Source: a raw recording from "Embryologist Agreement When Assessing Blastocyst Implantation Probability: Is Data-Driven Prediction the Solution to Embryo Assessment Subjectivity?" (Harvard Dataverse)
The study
Each recording follows one human IVF embryo in a microwell. According to the deposit's spreadsheets, embryologists and a model graded the videos for implantation probability, and three embryologists also gave morphology scores. There are no treatment or control groups.

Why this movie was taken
It is one recording of that collection, not chosen for what it shows, and may be uneventful. No treatment is recorded; insemination method, culture conditions, and this embryo's grade and outcome are not given. Grey is label-free transmitted light at one focal plane, with no fluorescent marker; the large ring is the well wall. The incubator is EmbryoScope-type (inferred). There are 378 frames about 15 min apart, from 0.8 h to 95.0 h on the instrument's clock (zero inferred to be insemination); frame 100 = 25.5 h, 200 = 50.5 h, 300 = 75.6 h. Pixel size is unknown. The 551 source frames were resampled to even steps by nearest frame, so an occasional frame repeats. The compressed video was shrunk to 360 px, with printed labels blanked, fixed contrast and no registration. Abrupt whole-field shifts in position, focus or brightness are probably from the instrument or handling.

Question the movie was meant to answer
How does this embryo's appearance change over the recorded period, and when?

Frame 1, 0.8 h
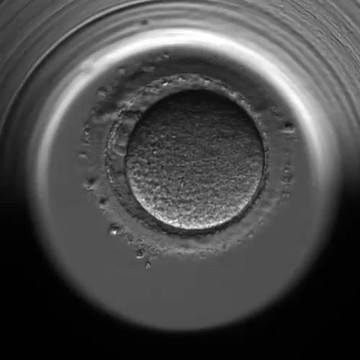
The system is a single human egg at the start of development. Its cytoplasm stores the maternal mRNA, proteins and mitochondria that normally support the first divisions, until the embryonic genome takes over, mainly around the four- to eight-cell stage. The glycoprotein zona pellucida encloses it and will hold the daughter cells together. In a fertilised egg, sperm-triggered calcium oscillations typically release metaphase II arrest, a second polar body is extruded within a few hours, two pronuclei form and migrate together, and cleavage begins at roughly a day. The recording tests how far, and on what schedule, this embryo follows that course over four days, using only shape and texture.

At present the egg is one smooth, round cell with evenly granular cytoplasm and no visible pronuclei, as expected at 0.8 h. It has drawn away from the zona, leaving a perivitelline space that is widest beside an elongated, flattened body, most likely the first polar body, perhaps in two pieces. This suggests meiosis I is complete; fertilisation itself cannot be confirmed yet. Only scattered specks, probably cumulus-corona remnants, cling to the outer zona, so the egg has been largely stripped, which at this hour would fit ICSI, though the method is unrecorded.

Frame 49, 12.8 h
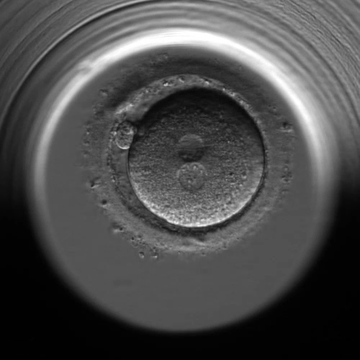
The egg has become a two-pronucleate zygote, the pattern expected of normal fertilisation. It stays a single cell with no nuclei visible through 6.8 h. By 8.8 h two pronuclei lie side by side, off-centre and faint, and by 12.8 h they are larger, sharper and near the middle. Probably nuclear envelopes have formed around the maternal and paternal chromosomes, and nuclear import is swelling both as DNA replication proceeds. In other zygotes, microtubules from the sperm centrosome and dynein bring pronuclei together and centre them, which fits this movement. Small bodies inside the lower pronucleus are probably nucleolar precursors; which parent supplied which pronucleus cannot be told.

From 10.8 h the cytoplasm looks finer and clearer at parts of its edge, perhaps because organelles are drawing inward along microtubules. The polar body rounds up and turns coarsely granular by 12.8 h, possibly degenerating. A small neighbouring body at the egg surface may be the second polar body, but its extrusion is not resolved. Cleavage has not begun.

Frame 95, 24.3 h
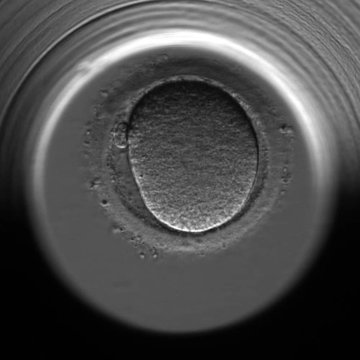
The zygote has left interphase and entered its first mitosis, and it is now changing shape, probably as cytokinesis begins. The two pronuclei stay pressed together near the centre, and their shared axis turns by roughly 45°, mostly after 19.5 h, while the nucleolar precursors gather at the interface. In other mammalian zygotes, human included, parental chromosomes and nucleoli collect at this contact zone before they unite (PMC12733754), so that probably explains the clustering here.

Both pronuclei are still faintly outlined at 22.0 h and gone together at 22.3 h, leaving evenly granular cytoplasm. This fits CDK1-driven nuclear envelope breakdown. In bovine zygotes, a microtubule array then forms around each parental genome before the two align as one spindle (PMC8563290); no spindle can be seen here.

The cell is still round at 23.8 h, begins to lengthen at 24.0 h and by 24.3 h is an oval that reaches the zona at one end, with a flatter flank below the polar body. Anaphase spindle elongation and actomyosin tension at the equator probably drive this, though no clear furrow is visible yet.

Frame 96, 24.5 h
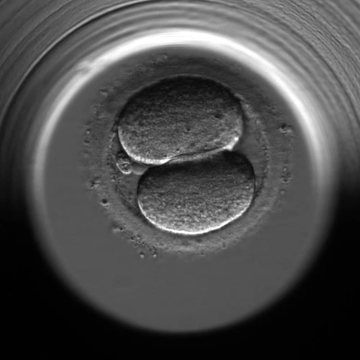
The zygote completes its visible first cleavage within about 15 minutes, becoming a two-cell embryo. The oval cell of 24.3 h is now two blastomeres of nearly equal size, the one nearer the well's bright rim slightly larger in this plane, with a boundary running right across between them. Such speed fits a RhoA-driven actomyosin ring, placed by the anaphase spindle, pulling the furrow inward while new membrane is added. A midbody bridge could still link the daughters, since final abscission would not be resolved here.

No large fragments appear, and both cells inherit similarly granular cytoplasm. The granular polar body has shifted into the cleft, probably carried by cortical flow or cell reshaping. Beside it lies a smooth, small body, either the second polar body or a cytoplasmic fragment. The furrow ending there suggests a roughly meridional cleavage, common in first divisions. Division comes about 2.3 h after the pronuclei vanished, matching the median of 2.3–2.4 h in other human embryos (PMC6823873); nuclei have not visibly re-formed.

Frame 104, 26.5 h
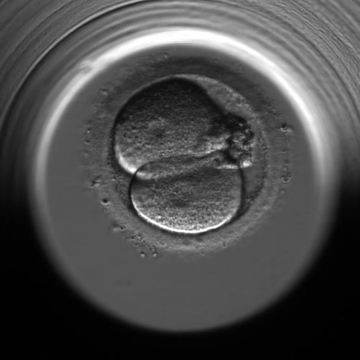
The two-cell embryo is fragmenting at its new cleft, so the clean division at 24.5 h did not last. By 24.8 h the cell border looks ruffled at the cleft opposite the polar body. At 25.0 h small rounded bodies already line the interface and one granular group protrudes from that cleft; by 26.3 h the cluster is larger, darker and coarser. Probably the cortex around the closing furrow is still contracting unevenly, so membrane detaches from it, blebs and pinches off cytoplasm. The pieces may lack nuclei, but their contents cannot be seen.

The blastomeres also shift against each other, overlapping in a lens-shaped zone as the larger one's flank draws back from the zona beside the cluster. The polar body leaves its cleft between 24.8 and 25.0 h, just as the granular group appears on the far side; it may have been carried out of focus or into the cluster. The same movement could have exposed fragments already formed out of plane. Slightly smoother patches inside both cells by 26.5 h could be re-forming nuclei or organelle rearrangement, but no nuclear outline is clear.

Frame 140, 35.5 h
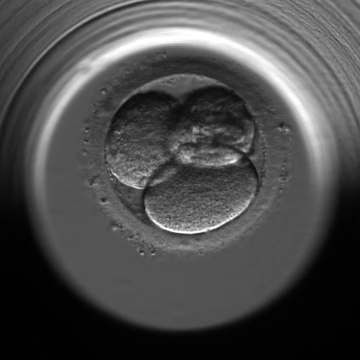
One blastomere has divided ahead of its sister, making a three-cell embryo. After 26.5 h the two cells settle from overlapping into a flat shared contact by 28.0 h and then change little until 32.5 h, probably passing through S phase and G2, though no clear nucleus is seen. By 34.0 h the larger cell is rounder and finer-grained, which fits mitotic rounding and nuclear envelope breakdown. It is still single at 35.0 h, and at 35.3 h two daughters with a notch between them have replaced it. The smaller cell is stretched along the contact around 33–34 h but remains undivided.

The 10.8 h since first cleavage lies within the usual human second cycle, 10.3–12.3 h for the middle half of one clinic's embryos (PMC6823873), and argues against abnormally rapid direct cleavage. Asynchrony between sisters is common, since each runs its own CDK1 clock.

The fragments loosen into a paler group against the zona by 28.0 h and persist there. From 35.3 h coarse material overlaps the nearer daughter, either these fragments displaced by division or newly shed ones; one focal plane cannot decide.

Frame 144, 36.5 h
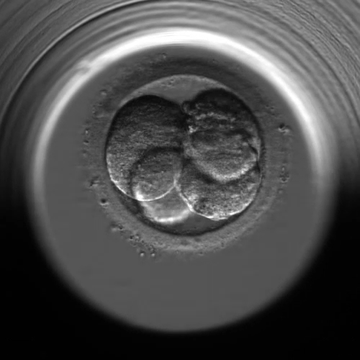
The second blastomere has now cleaved, making a four-cell embryo. From 35.5 to 36.0 h this cell shortens from an oval to a rounder shape while keeping fine, even granularity, as expected of mitotic rounding, when cortical tension rises and organelles disperse around the spindle. By 36.3 h two overlapping daughters have replaced it, so visible cytokinesis took 15 minutes or less. It divides about 1.0 h after its sister, within the range of other human embryos (median 0.7 h, upper quartile 1.3 h; PMC6823873), so this is a modestly asynchronous but ordinary second round.

By 36.5 h the daughters overlap less, probably because their cortices are still relaxing and new contacts are pulling them into place. One lies partly across a cousin, out of focus, so this spindle was probably tilted in depth; the four cells may be approaching a tetrahedral packing, and their relative sizes cannot be judged. The focused daughter's cytoplasm turns coarser, perhaps as organelles redistribute on mitotic exit.

Fragments persist over the nearby older daughter, with small round bodies now visible in the notch beside it; whether these are new or simply shifted is unclear.

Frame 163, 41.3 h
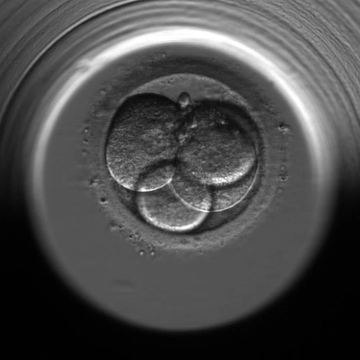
The four-cell embryo repacks its blastomeres and then enters a quiet interphase, with no further division seen. Most movement falls between 36.5 and 38.8 h. The lowest cell slides out from beneath its neighbour into the free space beside the zona, while two others come to lie almost one above the other. After that the arrangement barely changes. This probably reflects falling cortical tension after mitosis and early, cadherin-supported contacts pulling cells into the crossed, roughly tetrahedral packing suspected earlier. The outlines remain rounded and distinct, so there is no compaction.

A smoother round patch becomes visible in one blastomere by 39.8 h and stays in place to 41.3 h, probably a re-formed nucleus. In other human embryos, DNA replication and rising embryonic transcription occupy this stage.

Coarse fragments shrink to a few specks between the cells, perhaps displaced or out of focus rather than absorbed. A small body settles in the outer cleft by 39.8 h and persists; it could be a fragment or the lost polar body.

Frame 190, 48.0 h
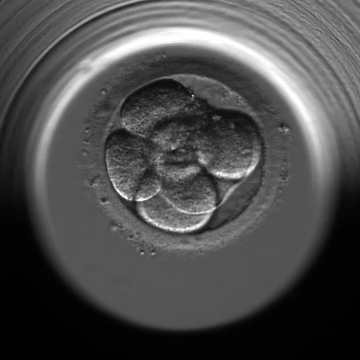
The embryo has begun its third round of cleavage, again asynchronously. The four cells barely move until 45.5 h. In the blastomere with the probable nucleus, a sharp round outline is still clear at 44.0–44.3 h, blurs at 44.5 h and is gone by 45.0 h, consistent with nuclear envelope breakdown. About an hour later, at 45.8 h, two overlapping daughters replace this cell, making five cells. It was born at 35.3 h, so its cycle took 10.5 h, slightly short of the 11.4–15.7 h usual in one clinic's embryos (PMC6823873) but far too long for direct cleavage. The daughters then slide apart, one moving into the free perivitelline space by 48.0 h, probably as cortical tension falls and new contacts form.

The two stacked cells opposite follow. Between 47.5 and 47.8 h two rounded outlines replace the upper one, which has probably divided, making six cells. At 48.0 h the deeper cell's rounded flank has become a taut, oblique edge away from the zona, perhaps the start of its own division, but overlap prevents a firm count. The lowest cell seems undivided.

The small cleft body leaves view by 45.8 h, probably displaced. Outlines remain distinct, so compaction has not begun.

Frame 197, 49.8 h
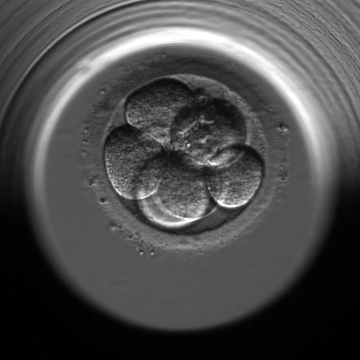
The embryo carries its third cleavage round further, reaching at least six blastomeres and probably seven or eight. The large cell on the side that was changing at 48.0 h is replaced by 48.3 h by several smaller, overlapping outlines, so its visible cytokinesis probably took 15 minutes or less. Through 48.8 h one rounded daughter slides out along the zona into free perivitelline space, while the taut oblique edge relaxes into curved borders. Probably mitotic tension is falling and new adhesive contacts are pulling the cells into a tighter packing.

Rearrangement slows after 48.8 h. A round cell settles above its neighbour, with another contour at its outer flank that may be a deeper sister, which keeps the count uncertain. From 49.3 h this cell carries persistent coarse streaks, most likely a wrinkled cortex or fragments lying over it; chromosomes cannot be inferred. Several cells, particularly the two on the opposite side, keep fine, even granularity. Outlines remain scalloped, so compaction has not begun.

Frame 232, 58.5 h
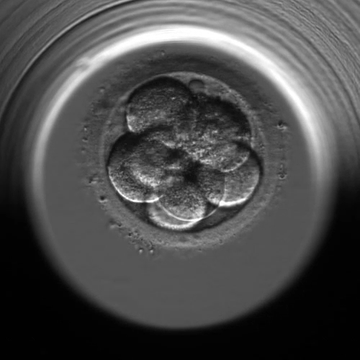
The embryo probably finishes its third cleavage round early in this interval, then settles into a long interphase at about eight cells. The broad lower blastomere, single at 49.8 h, is abruptly replaced at 50.0 h by two smaller outlines, and by 50.3 h one of them lies inward over its left-hand neighbour. A division there, probably the last of this round, fits best, although a cell sliding in from another depth could look similar. That would bring five cells to about eight in a little over four hours. By 52.8 h the cells meet around a dark central junction, and they barely move after that.

In other human embryos, this pause accompanies DNA replication and major embryonic genome activation, neither of which is visible here. The streaks over the round cell gradually give way to coarse granules, and its border with the upper neighbour blurs, perhaps through cortical relaxation and broader contact or through overlap. The outer margin stays scalloped, so compaction is not established.

A smooth, small body becomes clear in the outer cleft by 57.0 h, either a fragment or a polar body moving into focus.

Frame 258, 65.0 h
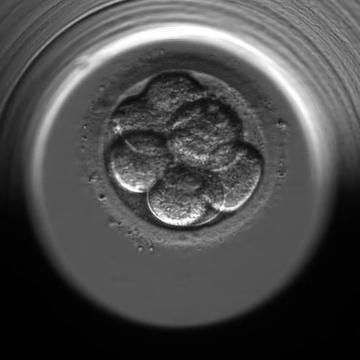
The embryo leaves its long interphase and starts a fourth cleavage round, probably passing from about eight to nine or ten cells. The blastomeres shift only a little until 62.8 h, although the large left-hand cell becomes rounder. Faint smooth patches, probably nuclei, show in several cells: one in the left-hand cell near 61.5 h is lost before that cell divides, consistent with nuclear envelope breakdown, and one in its upper neighbour is visible at 63.5 h.

At 63.0 h the left-hand cell is drawn out toward the centre with angular corners, and by 63.3 h a smaller cell has replaced it while the lowest cells are rearranged; it has probably divided, with a daughter hidden by overlap. The upper neighbour is clearer: still single at 64.8 h, it has two lobes separated by an outer notch at 65.0 h. These divisions come roughly 13–19 h after the preceding round, a longer cycle than before, as is typical once embryonic gene expression must support division.

Coarse granules replace the smooth cleft body by 62.8 h, through displacement or breakdown. Cells remain rounded and distinct; mitotic cortical tension probably opposes contact spreading, and compaction has not begun.

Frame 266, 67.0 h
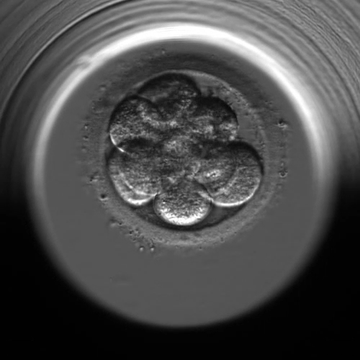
The embryo continues its fourth cleavage round, probably reaching ten to twelve cells, though overlap prevents a firm count. The upper cell's division is now confirmed: by 65.3 h its two lobes are separate, rounded daughters, and by 66.0 h the one nearer the left-hand neighbour bulges over it, probably while still under mitotic cortical tension.

The large, streaked central cell follows. It becomes angular at 65.8 h and stretches by 66.0 h; by 66.3 h a smaller outer cell and overlapping inner contours replace it, so it has most likely divided, perhaps leaving one daughter deeper inside. Such internal placement can bias cells toward the inner cell mass in later embryos, but fate cannot be read here.

Between 65.8 and 66.8 h the lowest pair also reshapes, with the deeper contour drawing back and a narrower cell remaining; this could be division or sliding. Double contours in both flanking cells at 67.0 h suggest overlapping neighbours. Central borders blur, probably from crowding in depth, but the deeply scalloped margin argues against compaction.

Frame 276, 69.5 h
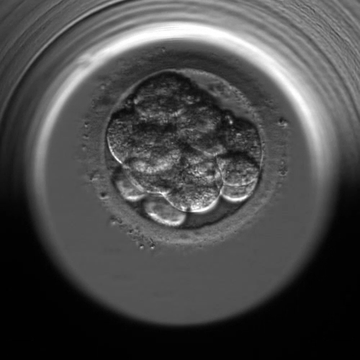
The embryo continues its fourth cleavage round, probably reaching a dozen or more cells, and its upper part may be starting to compact. The large right-hand cell reshapes from 67.8 h, and by 68.5–68.8 h a rounded, smaller cell lies below another along the zona, so it has most likely divided. Another rounded outline appears within the left group at 68.0 h, from division or a cell moving into focus.

From 68.8 to 69.5 h, the deep notches between the upper cells become shallow and their borders blur. In other human embryos, actomyosin tension at the free surface and E-cadherin adhesion flatten cells together this way; crowding after division could also contribute.

Beneath the lowest cell, one broad pale crescent at 69.3 h, probably a deeper blastomere seen out of focus, is replaced at 69.5 h by a separate, smooth, pale body in the perivitelline space. That cell may have divided, or it may have been uncovered as the lowest cell drew inward. A similar pale body lies beside the left flank from about 68.3 h, earlier seen only as a double contour, and is probably another deeper blastomere, though a large fragment is possible. Rounded lower outlines show compaction is at most partial.

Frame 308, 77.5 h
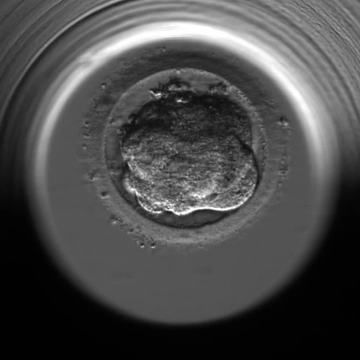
The embryo compacts into a morula, with its cells pulling together into one cohesive mass. Borders blur first among the central cells, by 72.3–73.5 h, while rounded cells still bulge below. The outer notches then shallow by 74.8 h, and between 74.8 and 76.3 h the group draws away from the zona along its upper left side, widening the perivitelline space. In other human embryos, rising actomyosin tension at the free surface drives this, while E-cadherin holds the expanding contacts. Such sealing prepares outer cells for polarity and later trophectoderm formation, which cannot be read here. The onset is fairly early: fully compacting embryos in one study began at 79.9 h on average (PMC9883889).

The pale lower bodies become granular from 70.8 h as they come into focus and merge into the mass by 76.3 h, which supports their being blastomeres. Small blebs and coarse debris gather on the upper flank from about 70.0 h and remain in the space above, probably excluded fragments. Lobes along the lower edge at 77.5 h show that compaction is nearly, but not fully, complete; no cavity is visible.

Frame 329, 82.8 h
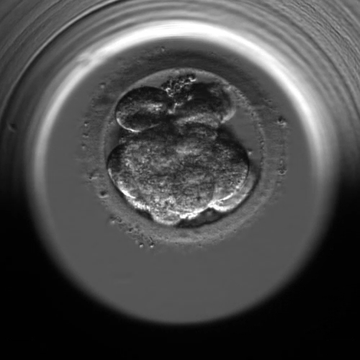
The morula partly loses its compact form: some cells round up at its edge while a large central mass stays cohesive. Until about 80 h the cells mainly shift within one mass, although a border already sets off a broad lower-right lobe by 78.5 h. At 80.5–80.8 h this lobe shrinks to a smooth, sharply bounded wedge, and at 80.5 h a rounded cell stands out briefly on the left flank before flattening again. Between 81.5 and 81.8 h a rounded cell becomes distinct in the upper-left perivitelline space, and by 82.8 h the upper-right part has narrowed into another lobe, with a deep constriction separating this pair from the main mass.

Mitotic rounding could weaken these cells' contacts, or a division could have pushed daughters outward, but no furrow was caught. Poor adhesion and exclusion is the main alternative; excluded cells from other human blastocysts often had lost chromosomes (PMC5575028), which cannot be judged here. Such loosening is common, seen in 59.8% of morulae in one study, where only 28.5% of these embryos showed it together with further division (PMC9883889). The main mass meanwhile spreads over the wedge cell, leaving a crescent, so contact there may be recovering or simply overlapping. Excluded debris gathers in the upper notch.

The near-complete compaction noted at 77.5 h was therefore not stable, and no blastocyst cavity is visible.

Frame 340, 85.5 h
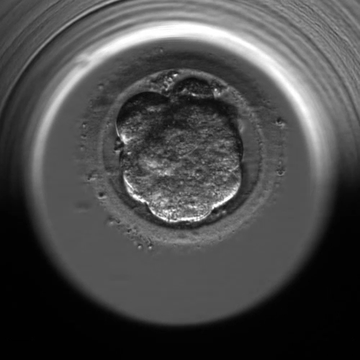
The morula compacts again, drawing most of its loosened cells back into one mass over about two hours. At 83.3 h the upper-right lobe gives way to a smaller rounded body with overlapping contours, while several curved borders show within the main mass; one or more cells have probably divided, though sliding in depth could look similar. By 83.8–84.3 h the deep constriction has filled in. The upper-left cell becomes a broad lobe of the mass, and the protruding wedge cell flattens into its margin by 85.0 h. Inner borders fade and the perivitelline space widens on both flanks.

This recovery argues against permanent exclusion of those two cells, but does not show that they were in mitosis: in other human morulae most loosening that later recovers is not linked to division (PMC9883889). Renewed cortical tension and adhesion probably pull them in.

A small, dark granular body still protrudes beneath the upper zona, beside debris, and is either a cell not yet drawn in or a large fragment. More debris collects in the left notch. The margin is still scalloped, so compaction is incomplete, and no cavity is visible.

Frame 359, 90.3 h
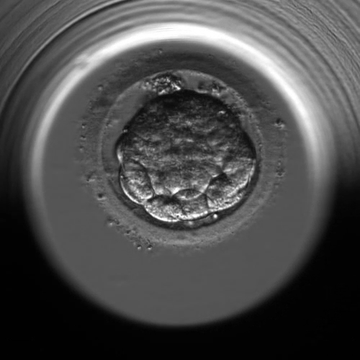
The morula completes its second compaction, then begins to show a layered organisation that may precede cavitation. From 85.5 to 87.0 h the upper notch fills in and the dark granular body beneath the zona flattens into the margin, so it was probably a cell being drawn in, though overlap in depth remains possible. Debris stays outside.

The smooth outline is brief. At 87.5–88.0 h the lower flank becomes lobed and a smooth, pale bulge appears at the lower right, probably a cell rounding up or a deeper one sliding out; by 88.8 h it has flattened into a margin that now spreads toward the zona. Sharp borders then emerge, and by 90.3 h a row of outer cells curves around a broad inner region, with a small lens-shaped profile between them. In other mammalian embryos, outer cells polarise, seal tight junctions and pump sodium, drawing water inward (in mouse, PMC3162003). The profile could be an early fluid pocket or simply a cell in section. The mass is about 9% wider at 90.3 h than at 87.0 h, which fits fluid uptake but also flattening, so no blastocoel is established.

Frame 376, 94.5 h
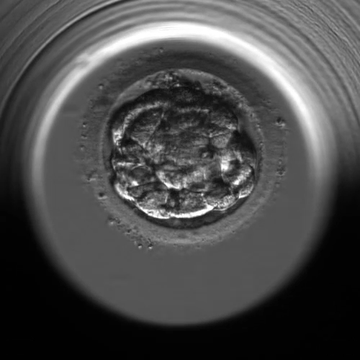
The morula is probably starting to cavitate: it reaches further toward the zona, and smaller outlines in its outer layer suggest some cells have divided. The lens-shaped profile persists to 91.5 h and is lost by 91.8 h, which gives no support to a lasting fluid pocket there. A lower-left cell bulges outward from 91.8 to 92.8 h, then rejoins the margin by 93.0 h, which fits brief mitotic rounding. Smaller outlines replace the broad lower-right cells between 92.8 and 94.5 h, although no furrow is resolved.

From 92.8 h wedge-shaped clefts open beneath the upper-left margin. By 94.5 h a curved band runs inside that margin, and the left perivitelline space has nearly closed. A bright, smooth patch also lies just inside the right-hand outer cells at 94.5 h. Fluid collecting between cells could explain all three: in other mammalian embryos, outer cells pump sodium, water follows, and tight junctions trap it, with small pockets later merging. Flattened cells seen edge-on, or renewed spreading, are alternatives. The mass is about 6% wider at 93.0 h than at 90.3 h and no wider at 94.5 h, so most later change is internal or along the upper flanks.

The centre is still filled with cells and the edge remains scalloped, so at 94.5 h there is no definite blastocoel or distinguishable inner cell mass.

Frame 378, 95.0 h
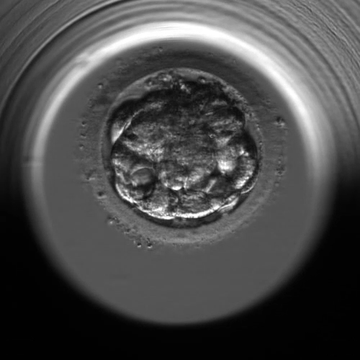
The embryo is probably opening small fluid spaces, but it ends the recording without a definite blastocoel. It is no wider across its middle than at 94.5 h; instead its upper flanks spread toward the zona, narrowing the perivitelline space there, and several borders across the upper centre fade. The curved band inside the upper-left margin sharpens into a single line by 95.0 h, with a smooth, clear wedge outside it. This could be fluid beneath a stretched outer cell, or simply that cell's thin cytoplasm.

In the lower-left group, a faint ring becomes a smooth, sharply bounded oval at 94.8 h and persists, slightly smaller, at 95.0 h. An early fluid pocket or vacuole is likely, though a large nucleus is possible. The bright, smooth patch inside the right-hand outer cells also persists through 95.0 h and could be a third pocket between them and the centre. In other embryos, such pockets exchange fluid and coarsen into one cavity (PMC8445475).

Cells still fill the centre, so this is a late morula, possibly beginning cavitation, and its later fate is unknown.

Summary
A zygote starts development on stored maternal products, divides without growing inside the zona, then uses cortical tension and adhesion to turn separate blastomeres into one tissue. Here, two pronuclei appeared at 7.3–7.8 h, met centrally, and vanished between 22.0 and 22.3 h. The first cleavage was complete at 24.5 h, and fragments gathered at the cleft by 25.0 h. Sister cells divided asynchronously: three cells by 35.3 h, four by 36.3 h, five by 45.8 h and about eight by 50.3 h. A long interphase followed until about 62.8 h, when major genome activation is expected from other work but cannot be seen here. A fourth round, from 63.0 h, probably gave a dozen or more cells by 69.5 h. The embryo compacted from about 72 to 77.5 h, loosened by 82.8 h and compacted again by 87.0 h, with a brief bulge at 87.5–88.0 h. It then layered, widened until about 93 h and probably divided further, perhaps with early fluid uptake, ending at 95.0 h as a late morula without a definite blastocoel.

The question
The movie answers this partly: clearly for the order and timing of the early stages, less so for later cell counts and cavitation. The embryo changes from one egg (0.8 h) through three unequally advanced blastomeres (35.5 h), about eight rounded cells (58.5 h) and a nearly compacted morula (77.5 h) to a wider, layered mass (95.0 h). Early change comes in bursts, at 24.5, 35.3–36.3, 45.8–50.3 and 63–69.5 h, separated by quiet interphases; after that it is nearly continuous, with the reversal of compaction at 80–87 h. Overlap in a single focal plane prevents firm counts after five cells and leaves cavitation unproven. Implantation potential cannot be read from these frames.

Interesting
First, compaction reversed and recovered (77.5–87.0 h). Mitotic rounding may temporarily overcome adhesion; poor adhesion in some cells is the alternative. The reversal is fairly certain, the cause is not: 59.8% of morulae in one study loosened and recompacted, and only 28.5% of those did so with further division (PMC9883889). Live imaging of chromatin, myosin and E-cadherin in donated embryos would show whether loosening cells are in mitosis.

Second, nucleolar precursors clustered at the pronuclear interface before breakdown, yet fragments appeared within about half an hour of an even first cleavage. Clustering is linked elsewhere to developmental ability (PMC12733754), so fragmentation may be a separate cortical fault. I am moderately sure of both sightings, but the link is a guess. DNA and membrane imaging, then single-cell sequencing, could test it.

Third, a smooth oval among the lower-left cells, a clear wedge at the upper-left margin and a smooth patch inside the right-hand outer cells at 95.0 h could mean fluid begins collecting at several sites. Confidence is low: a vacuole, nucleus or thin cytoplasm could look alike. Focal stacks, a fluid-phase dye, sodium-pump inhibition and longer recording would distinguish them.

